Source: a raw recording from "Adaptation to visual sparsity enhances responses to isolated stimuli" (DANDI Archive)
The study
The authors image genetically targeted neurons of the motion-vision pathways in the optic lobe of living, head-fixed Drosophila viewing light and dark patterns. They ask whether and how these cells adapt to stimulus sparsity, that is, whether contrast changes are rare and isolated or dense.

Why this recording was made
It is one of many, covering several ON- and OFF-pathway cell types. Here Tm2 neurons (OFF-pathway medulla cells) express GCaMP6f, brighter with more calcium (w+; R28D05-AD, UAS-GC6f; R82F12-DBD/+; female, 2-7 days old). One two-photon plane, 930 nm excitation. Top: fluorescence. Bottom: difference from each pixel's clip median (grey none, white brighter, black dimmer). This is the first minute (0-59.69 s) of 15 min: 195 frames, each averaging 4 raw frames, about 0.31 s apart at the stated 13 frames/s (the file also carries a conflicting rate of 3). Stimuli and their times are not recorded; scale and orientation are unknown. Background was subtracted and the images smoothed. Large alignment jumps were undone in 29 raw frames; remaining whole-image jumps are not neural activity, paired black and white edges may be tissue motion, faint stripes may be stray stimulus light, and speckle is photon noise. It was not chosen for its content and may be uneventful.

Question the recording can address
Does Tm2 calcium signal change during this minute, and if so where and when?

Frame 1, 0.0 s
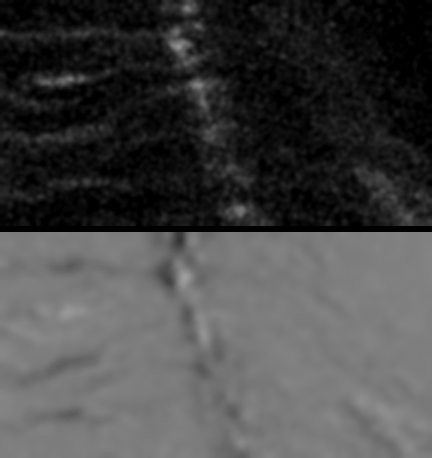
Tm2 neurons carry OFF signals, responses to dimming, from the medulla to the lobula. From other work, each visual column has one Tm2. It is driven mainly by the lamina cell L2, arborizes in several medulla layers, and sends an axon to the lobula, where its cholinergic terminal helps drive the OFF motion detector T5. Dimming at the cell's point in space depolarizes it, calcium enters through voltage-gated channels, and GCaMP6f brightens. The study asks whether that response is rescaled when contrast changes are rare rather than dense.

Here, several thin, roughly parallel neurites, probably Tm2 processes in neighbouring columns, run toward a brighter, patchy band where the cells likely branch and form synapses, possibly a proximal medulla layer. The fainter strip beyond it holds thin oblique fibres rather than patchy arbors, so it is probably Tm2 axons in the second optic chiasm, the tract that carries them to the lobula (PMC6797552), but orientation is unknown.

The cells show weak, uneven fluorescence, reflecting both resting calcium and how much indicator each process holds. One neurite sits above its clip median while neighbours sit below, which could be column-by-column calcium differences or a plane slightly off its usual position. Adjacent brighter and darker edges along the band favour displacement there, so this frame alone does not establish activity.

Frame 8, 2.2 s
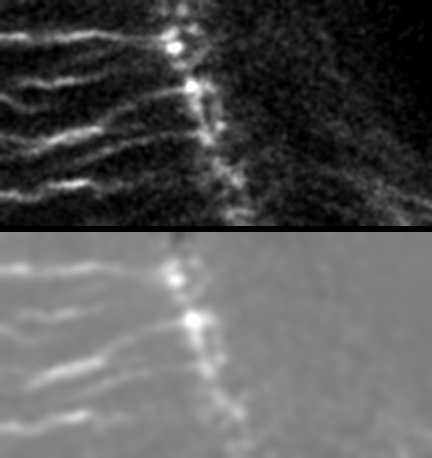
The Tm2 cells probably hold more calcium now than at the start, in several columns at once. Most neurites brighten sharply within the first 0.3 s. The band then climbs more slowly until 2.2 s, with the strongest gain at the compact spots where two neurites join it, probably local arbors packed with synapses and calcium channels. These increases now lack the matching dark edges seen at 0.0 s, so sideways displacement alone cannot explain them.

A rise shared across columns would fit dimming over a wide area, relayed through L2, but no stimulus time is recorded. GCaMP6f typically fades within several hundred milliseconds, so staying bright for two seconds suggests continued calcium entry.

The first jump is less secure, because the neurites also sharpen as if the tissue settled into focus. The oblique axons beyond the band show no comparable rise: they may belong to other columns, take in less calcium, or be poorly sampled by this plane.

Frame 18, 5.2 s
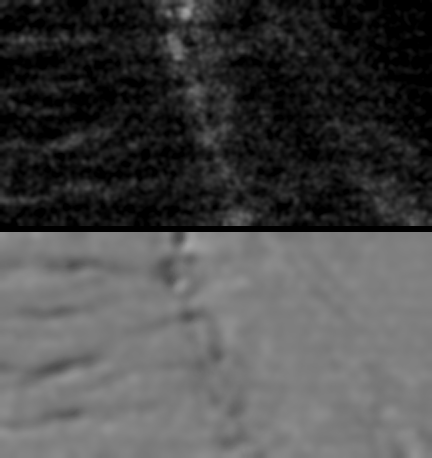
The Tm2 cells lose the shared brightening of the first seconds, and at least the early part of this decline is probably calcium leaving the cytosol. The compact spots where neurites meet the band fade most by 2.8 s. The rest of the band stays above its median until about 4.0 s, then nears it by 4.3 s. Most neurites stay thin and traceable as they dim, so focus loss alone is a weaker explanation. Pumps and exchangers probably clear calcium as entry tapers. GCaMP6f itself usually decays faster than this two-second decline, so entry probably wanes gradually. Weaker L2 drive, returning light or adaptation could each do this, and unknown stimulus times leave them unseparated.

The last drop, by 5.2 s, is less trustworthy. The neurites blur and nearly vanish while the oblique axon strip stays about as bright, which rules against a general loss of excitation light. With the band already diffuse at 4.6 s, tissue probably slipped partly out of plane, so darkness below the median need not mean inhibition.

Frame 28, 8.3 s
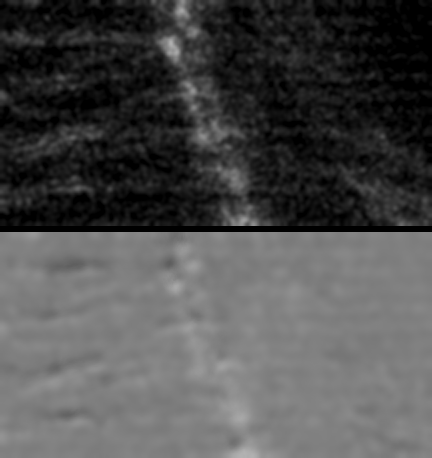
The Tm2 cells fire off the clearest calcium rise so far: many columns brighten together between 7.4 and 7.7 s, both along the neurites and throughout the band, where arbors reach roughly 1.5 to 3 times their median. The neurites were already sharp at 7.4 s and keep their positions as they brighten, so refocusing or a sideways shift cannot easily explain it. The gaps between them stay dark, which argues against stray light. Voltage-gated calcium entry through depolarization relayed by L2 fits best, though stimulus timing is unknown.

The columns do not follow quite the same course. At 8.0 s the near end of the band has lost most of its excess while the far end is still high and its last spot even climbs. Input probably reached the far columns slightly later, as a moving dark edge would do. The oblique axons rise too, by about a quarter to a third, much less than the arbors.

By 8.3 s most of the signal is gone, faster than the earlier two-second decline. Calcium clearance after brief entry is plausible, but the neurites also blur and gain paired edges, so motion exaggerates the fall. Before the rise, the dimming and blurring at 6.8 s probably reflected tissue motion, not inhibition.

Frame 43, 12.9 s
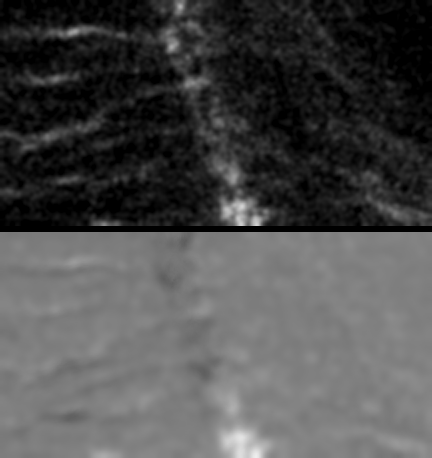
The Tm2 calcium signal becomes local, with different columns probably active at different times. One end of the band holds its clearest excess from 9.2 to 10.5 s, concentrated in compact spots there by 10.5 s. A short middle stretch is modestly bright at 11.4 s, and the far end flares by 12.9 s after sitting near or below its median at 12.3 s. Because columns map visual space, separate dim patches or a dark feature crossing the view could produce this sequence; without stimulus times, neither is established.

The final flare spreads well beyond the slight displacement shown by the neurites' paired edges, so local calcium entry is likely, although shifted tissue at the field's edge may add to it. A streak among the oblique axons also brightens slightly, too weakly to establish a rise there. The first end falls below median by 12.3 s while neurites remain traceable, consistent with calcium loss, but not proof of inhibition.

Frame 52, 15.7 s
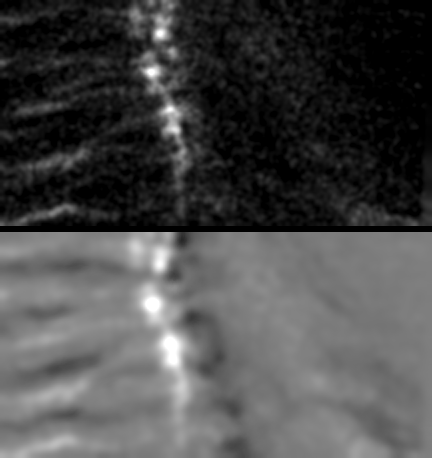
The Tm2 columns carry a strong calcium rise along the whole band, from the far end to the near end. The far-end flare of 12.9 s is followed at 13.2 s by arbors all along the band, most of them about twice their median, and every neurite brightens as a thin line without matching dark edges, so calcium entry is secure. By 13.5 s the far half has lost most of its excess while the near end and its neurite stay high. Neighbouring columns view neighbouring points in space, so this order over about 0.6 s fits a dark edge crossing the view; separate dimming events remain possible. At 7.7 to 8.0 s the far end lagged instead, so the order is not fixed. A compact middle patch then brightens alone at 13.8 s and mostly fades by 14.2 s, probably local input.

From 14.8 s the tissue is displaced: neurites and band sit about half a neurite spacing or more from their old places, so paired edges dominate. The band's slant also changes, suggesting deformation or a new plane. Within this new position, however, its compact spots brighten progressively to 15.7 s. That may be fresh synaptic calcium entry, but the narrowing band and fading axon strip leave depth drift possible.

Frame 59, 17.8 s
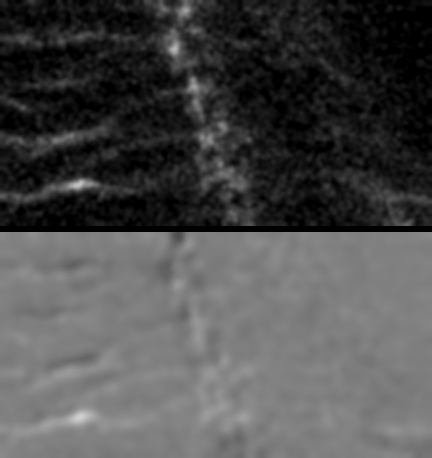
The Tm2 cells probably return close to resting calcium, then begin a small local rise. From 15.7 to 16.3 s the band's compact spots fade while several neurites stay traceable, so clearance of calcium may contribute. But the narrowed band also widens again, so depth drift weakens my case for fresh entry at 15.7 s. At 16.6 s the neurites blur almost away, and by 17.2 s both neurites and band are back near their usual places. The difference signal is then nearly flat through 17.5 s, so much of the earlier contrast came from displacement, with no strong activity left in this plane.

At 17.8 s one neurite flares along a short segment without an equally strong dark edge, and the nearby stretch of band brightens modestly. Calcium entry in one or a few columns, probably from local dimming, fits. The other neurites show faint paired edges, and this segment already looked bright at 15.7 s, so a thicker part settling into focus remains possible.

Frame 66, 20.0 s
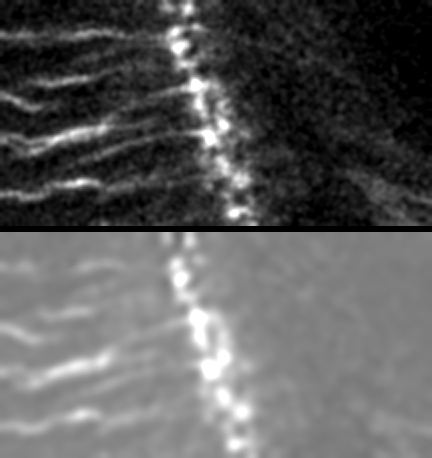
The Tm2 cells produce another very strong calcium rise, which spreads from one half of the band to the other. The single-neurite flare fades by 18.5 s, and at 19.4 s the columns are dim and blurred, near or below their medians. By 19.7 s most neurites brighten along the segments far from the band, along with the near and middle arbors, while the far end stays dark. By 20.0 s the whole band flares in compact spots, the far half to about three times its median, and thin neurites can be followed right up to them.

Refocusing may exaggerate the first step. The second is more secure: the neurites are already sharp and stay in place while the band gains most, without matching dark edges. Voltage-gated calcium entry into packed arbors fits best. The delay between the halves is too long for voltage spread along these processes, so the far columns were probably driven later. The far end also lagged at 8.0 s, whereas it led at 12.9 s; a dark edge moving one way and then the other would fit. The oblique axons rise by only about 30%, so a general gain in excitation light is unlikely.

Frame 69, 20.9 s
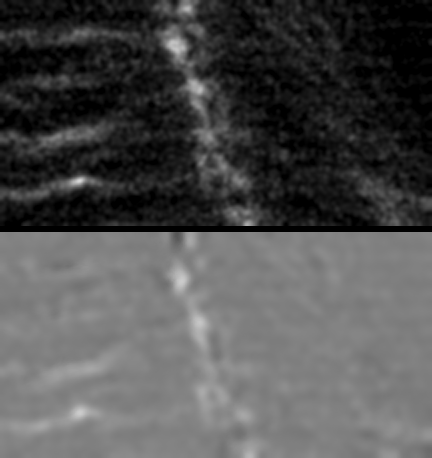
The Tm2 cells now clear most of the shared calcium rise within about 0.9 s, close to the expected GCaMP6f decay after brief entry and faster than the first two-second decline. Arbors and neurites fall at about the same pace: each keeps roughly 60 to 70% of its excess at 20.3 s and under half by 20.6 s. Local voltage-gated entry has likely stopped, and pumps and exchangers are taking over.

Columns do not fade in step: of two spots where neurites join the band, one stays bright through 20.6 s while the other has largely faded, and two neurites hold their signal longer than the rest. Different input timing or calcium load could explain this, as could slight tilt of the tissue.

By 20.9 s most neurites blur, so motion exaggerates the last drop, although one keeps a bright short segment. The oblique axons are at their brightest at 20.3 s, roughly half above their median, and still raised at 20.6 s, when the medulla is already falling. That argues against falling excitation light and probably reflects calcium in these axons, although the tissue is also most displaced then and may expose more of them.

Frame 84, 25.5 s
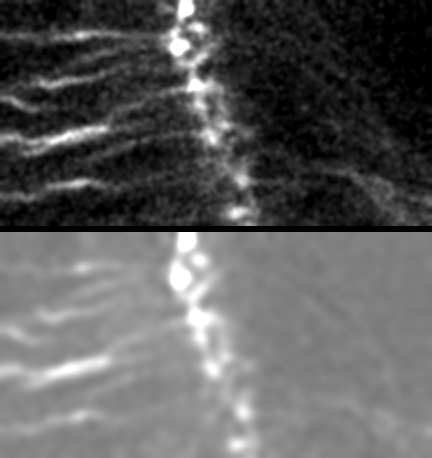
The Tm2 columns return close to resting calcium, then another very strong rise passes along the band from the far end to the near end. At 21.5 s activity lingers mainly in the compact spots at the near end and the neurite entering it. By 22.5 s these have largely faded, and through 24.6 s most cells stay near their medians, with only weak, often paired edges that fit small displacements.

At 25.2 s the far half of the band flares to more than three times its median with its neurites, while the near end stays at or below its median. By 25.5 s the near end and middle flare and the far half has already lost nearly half of its excess. One half falling as the other rises cannot be refocusing, so calcium entry in successive columns fits best, probably as a dark edge crosses the view. The order matches that of 12.9 to 13.5 s, about 12.3 s earlier, and is the reverse of 19.7 to 20.0 s. A repeating stimulus that alternates in direction would explain this, but that is a guess.

A faint thread now links the band to the oblique strip, probably a single Tm2 axon. It brightens by more than half with the medulla rise, so calcium probably rises in this axon too; its terminal is not in view.

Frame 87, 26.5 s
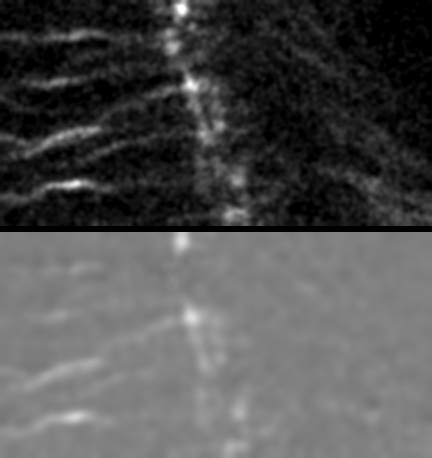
The Tm2 cells clear most of the passing rise within about 1 s, much as after the 20.0 s event. This time several neurites stay sharp and nearly in place throughout, so calcium removal is more secure than at 20.9 s. By 25.8 s the near-end spots, last to rise, have lost more than half of their excess and the middle about half, while the far arbors, already past their peak, fall more slowly. One big spot at the near end reaches its median by 26.5 s. That end lingered after the previous event, so slow decay is not a fixed property of those columns; different input timing is likelier.

One neurite near the far end brightens along a short segment at 25.8 s while the band falls, and stays bright. It may have received later input, or its thicker shaft may clear calcium slowly, though slight refocusing could add to the peak; the other neurites fall about as fast as the arbors. The oblique axons remain roughly a third above their median through 26.2 s and near it by 26.8 s, a small rise that outlasts the medulla peak.

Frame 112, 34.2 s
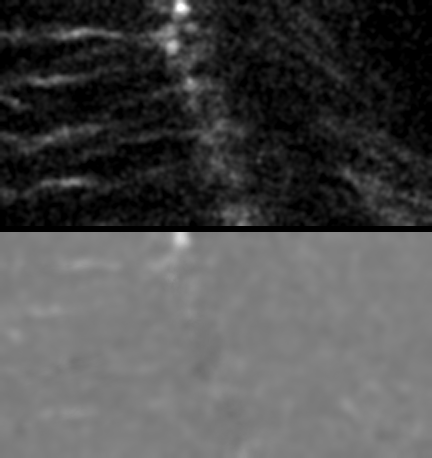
The Tm2 columns go back to weaker, local calcium changes, then share one more rise along the whole band. The big near-end spot that had reached its median by 26.5 s is bright again at 27.7 s with its incoming neurite, while the junction spot farther along has faded. This fits fresh calcium entry in a few columns. At 28.9 s much of the remaining band brightens modestly, but most neurites sit near their medians, so local input or a slight depth change could favour the arbors.

By 30.2 s most of this is gone, and the dark edges at 31.7 s mainly suggest displacement. At 32.0 s the near end and its neurite begin to rise. At 32.3 s all parts of the band and every neurite are bright, roughly 50 to 160% above median and in place, without matching dark edges, so shared calcium entry is likely. At 32.6 s the far end peaks while the middle is already falling. The near end leads and the far end lags, as at 19.7 to 20.0 s about 12.3 s before, so a repeated stimulus crossing the view is likely. This rise is weaker than those at 20.0 and 25.5 s, with no evidence yet why. By 34.2 s one compact near-end spot remains high. The oblique axons change little.

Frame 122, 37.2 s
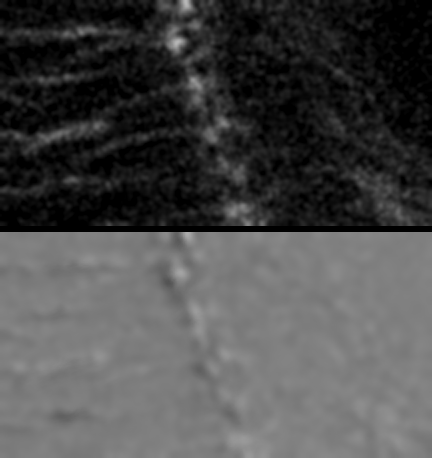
The Tm2 columns continue with small, local calcium rises that move between groups of cells, without another shared event. The repeatedly active end of the band stays high to 35.1 s. A middle junction spot brightens at 34.8 s, and by 35.1 s its incoming neurite can be followed as a continuous, brighter line right up to it. Arbor and neurite rising together fits calcium entry in one column or a few, probably from local dimming, although slight refocusing could help reveal the thin neurite.

By 35.7 s that pair has faded. The active end regains several compact spots at 36.3 s, then drops by 36.6 s as a spot at the far end flares briefly. Such staggered timing fits independent input to separate columns better than a common drive.

At 37.2 s dark edges along the neurite side of the band pair with bright ones opposite, so the band has mainly shifted. The oblique axons stay near their medians, so these local rises are not detected there.

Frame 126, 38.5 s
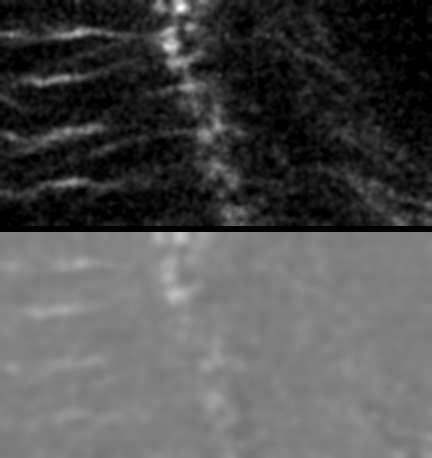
The Tm2 columns produce another very strong calcium rise that passes along the medulla band from the far end to the near end. At 37.5 s the far half of the band flares with its neurites, while the other half shows only the paired edges of displacement. By 37.8 s the flare has moved to the middle and near end, and the far half has lost more than half of its excess. Because neighbouring columns view neighbouring points in space, a dark edge crossing the view would fit, as would separate dimming events in quick succession. The order and timing repeat those at 25.2 to 25.5 s, 12.3 s earlier, so simultaneous wide-field dimming is a poor explanation and a repeated stimulus is likely. Line-by-line scanning offsets columns by less than 0.1 s, probably too little to account for it.

Calcium then clears, leaving a small excess by 38.5 s, mainly at the end that rose last. Far-end neurites peak one frame after their arbors and fall with them by 38.2 s, so later input to those shafts is as likely as slow clearance. One oblique axon rises by about a third at 37.5 s, much less than the arbors.

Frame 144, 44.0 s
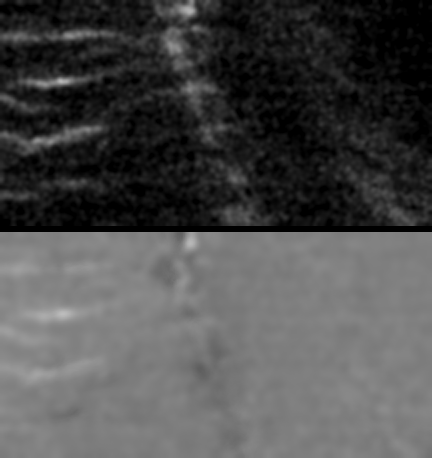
The Tm2 columns briefly return to local activity, then lose most of their excess calcium signal. At 39.4 s compact spots at both ends of the band are bright while the middle stays near its median. One neurite falls below its median as its neighbours stay above, so separate local inputs fit better than one shared decay after the 37.5 s event. Most of this excess is gone by 40.3 s, probably through calcium clearance.

From 41.2 s paired edges mark displacement, and by 42.2 to 43.1 s neurites and part of the band sit below their medians. Lower resting calcium, perhaps in brighter light, is possible, but tissue motion or depth drift prevents reading this as inhibition.

By 44.0 s several neurites brighten, one strongly, without a matching rise across the arbors. Calcium may be rising in those shafts, but a changed neurite outline and a dim neighbour also fit a tilted or shifted plane. The oblique axons show only faint streaks, so no rise is established there.

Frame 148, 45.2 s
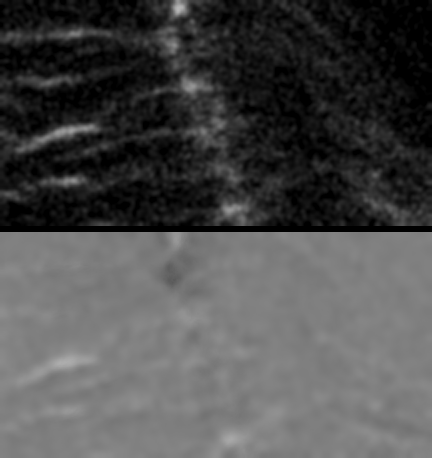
The Tm2 columns take on another very strong calcium load, along the whole band by 44.3 s. The tissue also sharpens from 44.0 s, exaggerating the jump. At 44.9 s, however, the same neurites can still be followed right up to arbors that are much dimmer, so focus alone cannot explain the peak. Brief voltage-gated calcium entry fits best. Gain is greatest at the mid-band junction spots and much weaker at the near end and its neurite, so drive or indicator level is uneven.

The near end falls first, back to its median by 44.9 s, the middle follows, and the far end's spot is still about 120% above median then and lingers to 45.2 s. The fading therefore runs from near to far, opposite to the 37.5 s passage and like the rise 12.0 s earlier at 32.3 s. Later input to the far columns, as from an edge moving that way, would fit, although the onset falls within one frame and one neurite's changed outline suggests some shift.

A faint thread leaves the lingering spot toward the oblique strip, possibly an axon; the strip's weak, partly paired streaks do not establish a rise there.

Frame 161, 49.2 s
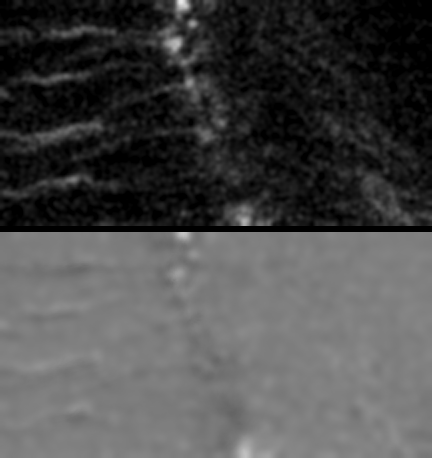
The Tm2 columns return to brief calcium rises that shift between groups of cells, with no shared event as strong as at 44.3 s. By 45.8 s three neurites brighten along their shafts, and the band end that was below its median gains a bright spot, while the middle barely changes. By 46.5 s those shafts fade as the middle arbors brighten, though a dark edge on the band's neurite side means displacement contributes.

The mid-band rise at 48.0 s is more secure: the junction spot and adjoining arbors, dimmer at 47.4 s, brighten in nearly the same place along with two neurites, then fade by 48.6 s. Brief calcium entry into neighbouring columns, probably from local dimming, fits.

At 49.2 s both ends are bright, but the far-end spot has moved, with darkness beside it, and the neurites' paired edges suggest a different direction of shift. Tissue deformation or tilt is therefore likely. A rounded outline newly visible among the oblique axons also suggests a depth change rather than a calcium rise in them.

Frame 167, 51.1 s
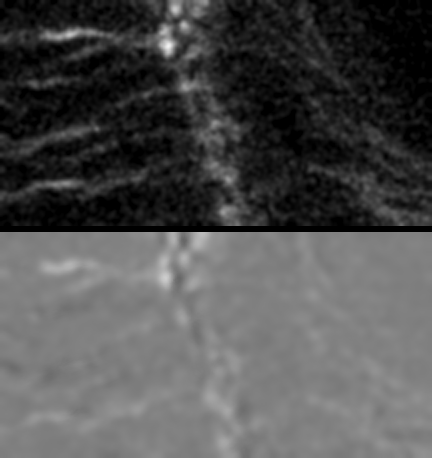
The Tm2 columns produce another very strong calcium rise that passes along the band, in the same order as at 25.2 and 37.5 s and about 12 s after the latter. At 49.5 s the far half of the arbors flares with its neurites, while the opposite end shows little beyond paired edges of displacement. By 49.8 s the middle junction and that opposite end flare, and the far half has already lost much of its signal. The tissue also sharpens after 49.2 s, but focus alone cannot easily explain one half falling as the other rises. Successive dimming of neighbouring points in visual space, probably by a dark edge that moves this way on a regular schedule, fits; separate dimming events remain possible.

Arbors lose most of the excess by 50.2 s, consistent with rapid clearance, but the last end to rise stays high to 50.8 s. One far-end neurite rebrightens at 50.2 s as its arbors fade, suggesting later input or slight refocusing. One oblique axon rises by about half at 49.5 s with the far arbors, so calcium probably rises in it too. At 51.1 s paired edges mark displacement, so the axons' clearer outlines then add no evidence.

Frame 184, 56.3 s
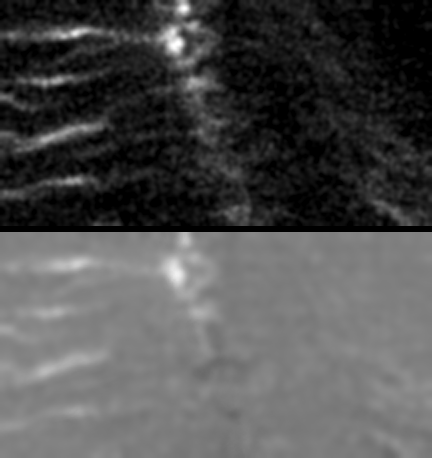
The Tm2 columns first fall back toward resting calcium, then one end of the band takes on a strong new load. The end still bright at 51.1 s is near its median by 52.0 s and below it, with its neurite, by 52.9 s, while the middle junction stays modestly high. Calcium clearance in one group during weak local input to another fits, although paired edges at 53.5 and 55.4 s show continuing displacement.

By 56.3 s that end's compact spot flares together with its incoming neurite, without an equally strong dark edge, so calcium entry is likely, probably from local dimming or the leading part of a stimulus reaching these columns first. Other neurites brighten too, yet the opposite half of the band stays near or below its median, as it was at 56.0 s. Those shafts may therefore be rising ahead of the far arbors, though their earlier blur and a newly visible neurite segment leave tissue tilt possible. The oblique axons do not brighten with the flare.

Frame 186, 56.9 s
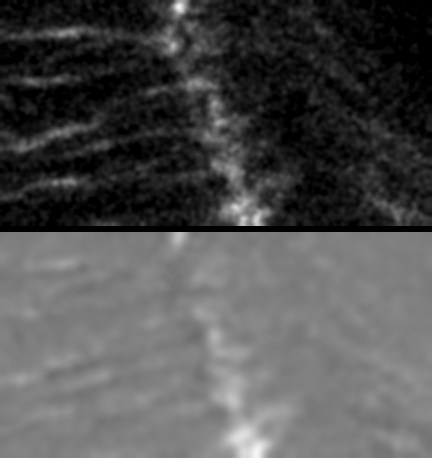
The Tm2 calcium rise passes along the medulla band, from the end already active at 56.3 s into the previously quiet half. By 56.6 s the middle and far arbors flare very strongly without matching dark edges, while the first end's spot stays bright. By 56.9 s that spot is at or slightly below its median and the middle has lost most of its excess, but the far end remains high. Thin neurites can still be followed toward the dimmer arbors, so calcium clearance explains the fall better than focus alone.

The quiet half's shafts brightened before its arbors, perhaps from staggered input or tilt. The end that rose last at 49.8 s leads here, so direction is not fixed by the tissue. The near end likewise led at 19.7 and 32.0 s, and this rise comes about 12.3 s after the one at 44.3 s. A dark edge crossing the view in alternating directions would fit; separate dimming events remain possible. The oblique axons gain only faint streaks, so no rise is established there.

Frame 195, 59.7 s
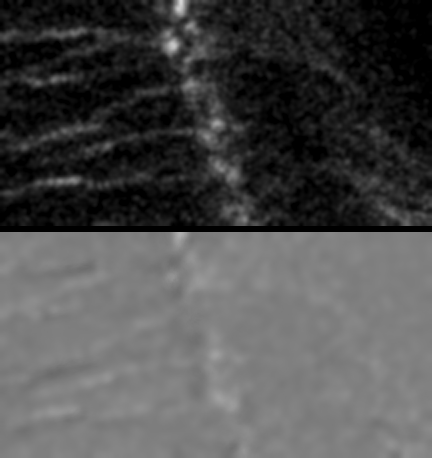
The Tm2 columns clear the calcium rise that passed along the band, then show only weak, local changes. The far arbors, last to rise, lose much of their excess by 57.2 s and most by 57.8 s, while the first end and middle fall below their medians. Calcium clearance explains the far-end loss, but blur and a dark line along the band's neurite side mean this dip need not be inhibition. An oblique process leaving the far end may be an axon, or tissue exposed by tilt.

At 58.8 s one neurite brightens strongly without its arbors. By 59.1 s middle and far arbors rise modestly, probably from local calcium entry. By 59.7 s paired edges dominate, although neurites and spots are sharp.

Over the minute, strong Tm2 rises came on a regular schedule, with gaps of about 5.5 to 7 s and a near repeat every 12.3 s, and the end of the band that led mostly alternated from one to the next. That regularity points to a repeated visual stimulus, probably an edge moving back and forth, with small local rises between. Terminals are not clearly in view, and adaptation cannot be judged without stimulus times.

